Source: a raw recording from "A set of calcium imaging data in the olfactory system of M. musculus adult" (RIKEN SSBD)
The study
Two-photon GCaMP imaging in living adult mice of olfactory sensory neurons (cell bodies in the epithelium, axon terminals in the bulb) and of mitral/tufted cell dendrites in olfactory bulb glomeruli, under controlled nasal airflow and odor presentation. The series vary airflow rate, odor, dilution, and periodic versus continuous airflow.

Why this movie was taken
It is one trial of many, from the olfactory bulb; mitral/tufted dendrites in glomeruli are the inferred target. GCaMP variant not recorded. Odor: octylamine 1:100, with continuous nasal airflow instead of sniff pulses (both inferred from file labels); the odor itself may be pulsed. Both panels show the same 509 x 24 µm strip, 0.66 µm per pixel. Top: fluorescence in gray, fixed contrast. Bottom: dF/F against the 47-52 s mean, blurred by 4 µm: black no change, red +30%, yellow +80%, white +150% or more (clipped), blue -25%, cyan -50%. 207 frames, 0.106 s apart, each the mean of 3 scans, covering 47.0-68.8 s of a 76 s recording. Stimulus times are not recorded; odor onset near 54 s is inferred from signals in sampled trials of this series. No motion or bleaching correction; detector offset not subtracted.

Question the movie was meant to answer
Does fluorescence in this strip change around odor presentation under continuous airflow and, if so, where, when, in which direction and with what time course?

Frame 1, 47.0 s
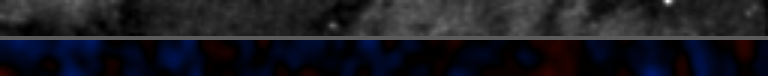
The strip probably crosses several glomeruli of the olfactory bulb in a living mouse. In each glomerulus, axons of sensory neurons expressing one odorant receptor release glutamate onto the apical dendrite tufts of mitral and tufted cells, the bulb's output neurons, while periglomerular and short-axon cells shape that input through inhibition. When the tufts depolarize, calcium enters through NMDA receptors and voltage-gated channels, and GCaMP brightens, lagging the electrical activity. Sniffing normally delivers odor in pulses, and many sensory neurons also respond to airflow itself. Steady airflow removes that imposed rhythm, so the trial asks which glomeruli octylamine, an amine, excites or suppresses, and whether the response lasts or adapts.

The dendrites are now at rest, about 7 s before the inferred odor onset. Resting GCaMP fills broad, diffuse neuropil patches separated by darker gaps, which may be glomerular borders or vessels; the strip is too narrow to outline whole glomeruli. The few bright puncta could be small processes or cell bodies. Departures from baseline are weak, patchy and of both signs, with no glomerulus-sized domain clearly active. Photon noise, slight tissue movement and ongoing spontaneous activity could all contribute, and one frame cannot separate them.

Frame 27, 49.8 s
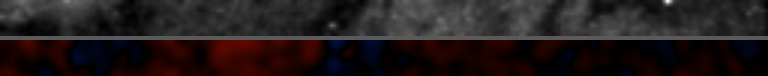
One domain of dendrites has probably fired a brief shared burst about 4 s before the inferred odor onset. The dim neuropil patch bordered by the dark gap with the small bright punctum was near baseline until 49.5 s, then rose within about 0.1 s to roughly 10% above rest across its whole width, about 120 µm, a plausible glomerular size. By 49.8 s it is already subsiding, still raised over some 75-80 µm. Coherence over one patch argues against photon noise. Its neighbours stayed within about 2% of rest, which argues against a tissue shift, though small axial movement confined to this depth profile remains possible.

The brighter neighbouring patch rose weakly near 47.4 s and dipped slightly below baseline by 48.4 s, so the two patches do not fluctuate in step. In other work, gap junctions and glutamate spillover synchronize the tufts within a glomerulus; that, or sensory input driven by the airflow, could produce such patch-wide events. This activity falls inside the baseline window, so later octylamine responses must stand out from it in size or duration.

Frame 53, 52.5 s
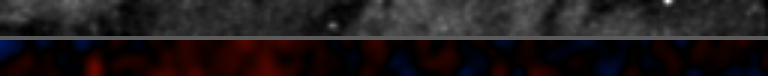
The dendrites are still in their pre-odor state, fluctuating around rest without any sustained activation. The dim domain's rise just before 49.8 s was over by about 50.0 s and had turned into a dip of some 4% by 50.7 s. It dipped again at 52.1 s and is now weakly raised, by about 5%. The neuropil at the nearby end of the strip rose about 6% at 51.5 s, gone half a second later. The largest swings belonged to the brighter middle patch, which fell about 6% at 51.3 s and rose about 9% at 52.3 s, again for only 0.2-0.3 s.

Each domain moved alone while its neighbours stayed near rest, so these swings are unlikely to be whole-field movement. Brief spontaneous bursts shared among tufts of one glomerulus, then calcium clearance, could produce such patch-wide changes; small local axial tissue movement remains possible, and photon noise weighs most in dim neuropil. These swings of both signs, about 10% or less, are the background an octylamine response must exceed or outlast.

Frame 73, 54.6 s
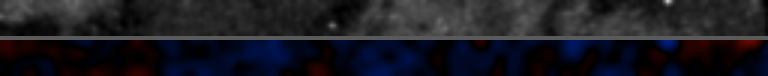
The mitral/tufted dendrites show no clear octylamine response yet, although the inferred onset near 54 s has passed. The brighter neuropil patch made the largest swing: at 52.8 s it rose together over roughly 130 µm, still under 30%, faded by 53.2 s, lay slightly below baseline by 53.9 s, and was mixed again at 54.3 s. A brief burst shared among tufts followed by calcium clearance could do this, but so could small axial tissue movement, and the rise preceded the inferred onset.

The dim domain's rise at 52.5 s was likewise gone by 52.8 s. Both patches are now slightly below baseline, as they were at 53.9 s. Periglomerular inhibition can suppress tufts during odor, but this dip is too weak and too new to count as that. If onset really is near 54 s, odor delivery, receptor transduction and GCaMP's own lag could still be delaying a response; a non-responding set of glomeruli remains equally possible.

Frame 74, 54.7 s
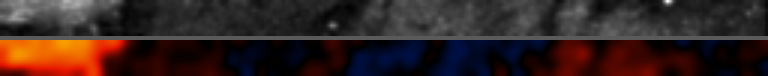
One glomerulus's mitral/tufted tufts have now responded strongly, probably to octylamine. The brighter neuropil at the end of the strip, beyond the dim domain, was near baseline at 54.6 s. One frame later, about 0.1 s, it is raised together by roughly 40-65% over some 70 µm, ending sharply at the dark gap. This far exceeds the earlier swings, and the stationary puncta argue against a large tissue shift. The strip's edge cuts the domain off, so its full width is unknown.

So abrupt and shared a rise suggests synchronous sensory glutamate release, probably reinforced by tuft coupling, with calcium entering faster than it is cleared. A large spontaneous burst is possible until the signal proves to last.

The far patch beyond the middle neuropil rises weakly, no more than about 30%, while the middle neuropil stays slightly below baseline. This selectivity fits receptor-specific input, but those smaller changes remain within background. A wholly non-responding strip now looks unlikely.

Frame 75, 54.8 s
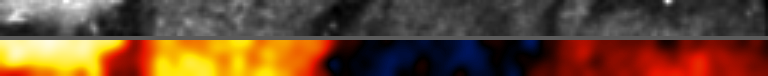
A second glomerulus has probably joined the response: the dim domain's mitral/tufted tufts went from near baseline to roughly 60-85% within one 0.1 s frame, together across about 120 µm, stopping sharply at the dark gap. The edge glomerulus kept climbing, to about 100% on average and 130% in places. The gap between them rises only about 20%, so these look like separate units, with tissue or a vessel dividing them.

The roughly 0.1 s lag could reflect receptors of lower octylamine sensitivity, whose sensory axons need longer to drive their tufts, or differences in odor arrival or local inhibition.

The far patch has also strengthened, to about 15-20% on average and 30% in places, now well beyond its earlier fluctuations. The middle neuropil stays flat or slightly below baseline, which fits receptor-specific input and argues against whole-field movement; suppression is not established. Near-simultaneous recruitment of several domains makes an isolated spontaneous burst in the edge glomerulus less likely and an odor response more likely.

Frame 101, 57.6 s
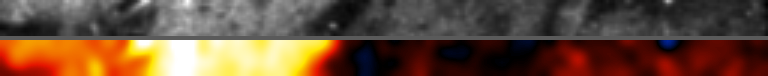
The responding glomeruli are firing in a regular train of surges, one about every 0.6 s (near 1.7 Hz), which makes a single spontaneous burst very unlikely and supports an octylamine response. The dim domain's tufts leapt to about 200% by 55.05 s and have peaked five times, each peak lower, down to about 163% at 57.4 s, with troughs of about 75-100% between. The edge glomerulus peaked with each surge, from about 110% down to 92%, and fell to roughly 30-40% in the troughs. It leads its neighbour by about 0.07 s every cycle, so the two share one rhythm with a small, stable delay; at 57.6 s both are falling toward the next trough.

Steady airflow has therefore not made the output steady. The rhythm began with the response and was not detectable before it, so pulsed odor or breathing-linked odor delivery is more likely than airflow alone. Mitral/tufted cells in other mice follow odor pulses at 2 Hz and well above (PMC9145232). Intrinsic bursting is less likely to be so regular from the first cycle.

The outer far patch peaks with the dim domain, but only at 40% first and 20% now, probably through receptor adaptation or growing inhibition. The middle neuropil does the reverse, dipping about 3-5% at the surges and rising about 4-14% between them; lateral inhibition could do this, as could weak excitation arriving out of phase or small axial movement.

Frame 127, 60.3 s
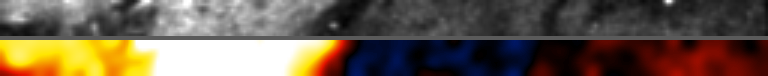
The glomeruli are still driven 6 s after the inferred onset, by the same surge about every 0.6 s, with no cycle missed. The dim domain's peaks have stopped declining and are growing again, from about 165% near 58 s to about 195% at 59.8 s, and its troughs have risen from about 80% to nearly 110%. The edge glomerulus instead holds peaks just above 80% and troughs of 20-30%, still leading by about 0.07 s. Calcium has not returned to rest in either, so each burst arrives before the last has been cleared. One clock with different gains suggests a shared rhythmic input, pulsed odor or breathing, with adaptation or local inhibition set separately in each glomerulus; renewed growth in the dim domain could reflect waning inhibition or facilitation.

The outer far patch still peaks weakly with the dim domain, at about 15%. The inner far patch, nearer the middle, peaks instead just before the edge glomerulus's troughs, so these two parts probably belong to different glomeruli.

The middle neuropil repeats its reversed cycle, about 4-6% below baseline at each dim-domain peak and 6-12% above between them. The bright punctum in the nearby dark gap hardly follows the rhythm in brightness or place, so axial movement is now a weaker explanation. Lateral inhibition, perhaps through short-axon cells, fits the dips; because the rises are larger than the dips, weak excitation in another phase fits as well.

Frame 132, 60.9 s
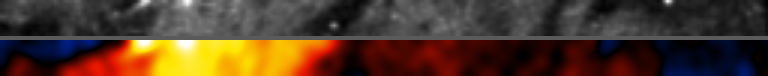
The surge train has ended: after the tenth surge, peaking near 60.4 s, no domain has started another, although by the 0.6 s rhythm one should now be rising. The edge glomerulus's tufts fell from about 80% to 50% at 60.5 s, 30% at 60.7 s and nearly zero by 60.9 s, well below the 20-30% at which every earlier trough had turned. The decline is no faster than between surges, so firing has probably nearly stopped while pumps and exchangers go on clearing calcium. Slight negativity in much of the domain hints at lost resting activity or inhibition, but is too new to judge.

The dim domain's tufts fell from about 195% to about 80%, near the floor of earlier troughs, and have not turned upward; clearance from a higher peak is enough to keep them raised.

The middle neuropil turned from about 8% below to 8% above baseline, as in each earlier gap between surges. The outer far patch lost its weak elevation. All domains dropping the rhythm together points to loss of a shared drive, such as the end of the odor or of its pulses, more than to separate adaptation in each glomerulus.

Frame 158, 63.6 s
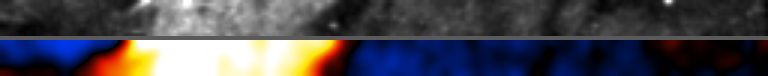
The glomeruli have parted after the surge train: one climbs into a steady plateau while its neighbour falls below rest. The dim domain's tufts turned at about 80% near 61.0 s, reached 120% by 61.4 s and about 150% by 62.0-62.2 s, and have held there without any 0.6 s modulation. The climb took about 1 s, against 0.3 s to reach 200% at odor onset, and was largest in the half nearest the edge glomerulus. A slow, unmodulated return fits self-sustained or rebound excitation among coupled tufts better than another odor pulse; steady residual odor on its receptors is also possible, and odor offset is unknown.

The edge glomerulus did not rejoin. Much of it sank to about 25-35% below baseline by 61.3-61.8 s and has recovered to roughly 15% below. The inner far patch fell about 10% below at 61.5 s and the outer far patch about 7% at 61.2 s, the outer regaining rest by about 63 s. Several previously excited domains thus undershot together, as expected if resting firing is lost through periglomerular or lateral inhibition, or through an after-hyperpolarization in each.

The middle neuropil slipped more slowly, from about 9% above to 6-10% below baseline. Wider inhibition fits, but movement or bleaching could contribute to so small a change.

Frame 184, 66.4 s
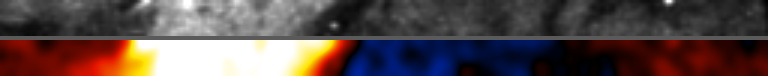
The edge glomerulus is recovering from its suppression while its neighbour stays strongly driven. Its tufts climbed steadily from roughly 15% below baseline, passed rest near 65 s and are now weakly raised, by about 10-15%. From the low point near 61.7 s, recovery has taken over 3 s, against a 0.1 s odor-evoked onset, and carries no 0.6 s rhythm, so it looks like tonic firing gradually returning as inhibition or an after-hyperpolarization wanes, not a new burst.

The dim domain's tufts have crept up from about 155% to 165-170%, with only a shallow sag near 64.5 s. Because the edge glomerulus recovered without its neighbour quieting, direct lateral inhibition from that neighbour explains the suppression less well, unless that inhibition adapts. Continuing octylamine input or self-sustained excitation could still maintain the plateau, though four seconds without surges makes the earlier rhythmic drive an unlikely source.

The outer far patch rose slowly alongside, from rest to nearly 10%, while the middle neuropil stayed about 5-10% below baseline. These opposite signs argue against bleaching alone, but slow axial drift could contribute to all the weak changes.

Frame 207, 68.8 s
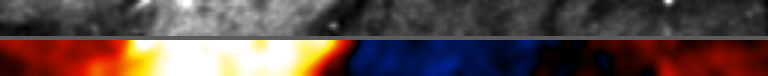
The strongly driven glomerulus is only beginning to relax, about 14 s after it joined the response. The dim domain's tufts held about 165-170% until roughly 67 s, then eased to about 150-155%, a loss of about a tenth, and have levelled off. The gaps between odor-driven surges emptied half of the signal in 0.3 s, so this shallow sag means firing continues, slightly weakened by falling input, adaptation or slow loss of self-sustained excitation. The sag is deeper near the edge glomerulus than at the far side of the domain.

The edge glomerulus held its weak elevation, roughly 15-20%, without a new surge, consistent with tonic firing restored. The strip between it and its neighbour is raised more, about 35-40%; it follows the edge glomerulus's slow climb more closely than the neighbour's plateau, so scattered light alone is unlikely to explain its rise, though light may add to its level.

The outer far patch crept up to about 13%, while the middle neuropil stayed about 5-10% below baseline. Such sustained opposite offsets fit weak excitation beside mild inhibition, but slow axial drift remains possible. The recording shows rapid, glomerulus-specific activation, a train of ten surges, then diverging late phases; without the odor offset time, sustained drive and after-discharge cannot be separated.

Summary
In each olfactory bulb glomerulus, sensory axons carrying one receptor type excite mitral/tufted tufts, local interneurons shape that drive, and GCaMP reports the resulting calcium with some lag. This movie probably samples parts of several glomeruli. From 47.0 to 54.6 s the tufts only fluctuated, by about 10% or less, one domain at a time. At 54.7 s the edge glomerulus rose abruptly, and by 54.8 s its dim neighbour had joined, most likely through octylamine-evoked input. Both then went through ten regular surges, one every 0.6 s, until 60.4 s, the edge glomerulus leading by about 0.07 s. The dim domain swung between about 75-110% and 160-200%, the edge glomerulus between about 20-40% and 80-110%. The train stopped in all domains together. The edge glomerulus then sank to about 25-35% below baseline in places, passed rest again near 65 s and ended 15-20% above it. Its neighbour instead climbed over about 1 s to a smooth plateau near 150-170% that had sagged by only a tenth at 68.8 s. The outer far patch surged weakly and adapted, from 40% to about 15%; the middle neuropil cycled in the opposite phase.

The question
The movie answers this partly. Fluorescence clearly changes soon after the inferred odor onset, and the change is confined to particular domains: 54.6 s shows rest, 54.7-54.8 s the onset, and 54.8-60.4 s a train of surges at about 1.7 Hz. Two neighbouring glomeruli are strongly excited. One ends its excitation by 60.9 s and is then suppressed (61.3-64 s), while the other stays high to 68.8 s. The outer far patch responds weakly in the same rhythm. Slow late offsets in the middle and far patches are less secure, because axial drift could produce them. One trial without stimulus times or an odor-free control cannot prove that octylamine caused the response, separate sustained drive from after-discharge, or show full recovery.

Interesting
First, the output surged every 0.6 s despite continuous airflow. The rhythm started with the response, kept time for ten cycles and stopped everywhere at once, with no trace detected before or after. Pulsed odor, or breathing acting on odor delivery, explains this more simply than network bursting; mitral/tufted cells elsewhere follow odor pulses at such rates (PMC9145232). I am confident of the rhythm and unsure of its source. Recording respiration and odor concentration, and imaging sensory terminals, would settle it.

Second, the neighbours parted after the train: the edge glomerulus fell below rest while the dim domain climbed slowly to an unmodulated plateau. The undershoot could reflect periglomerular or lateral inhibition or an after-hyperpolarization; the plateau could be self-sustained excitation or lasting input from residual odor. I am confident of the divergence and unsure of its cause. Repeated trials with known odor offset, local GABA-receptor block and imaging of the sensory terminals would test it.

Third, the middle neuropil dipped at its neighbours' surges and rose between them, cycle after cycle, while the bright punctum beside it hardly changed. Movement is therefore a weaker explanation. Short-axon cells, which provide interglomerular inhibition (PMC6565375), could cause the dips, but the rises are mostly larger than the dips, so weak excitation in another phase is as likely. Silencing short-axon cells, with a calcium-insensitive reference marker, would separate these.

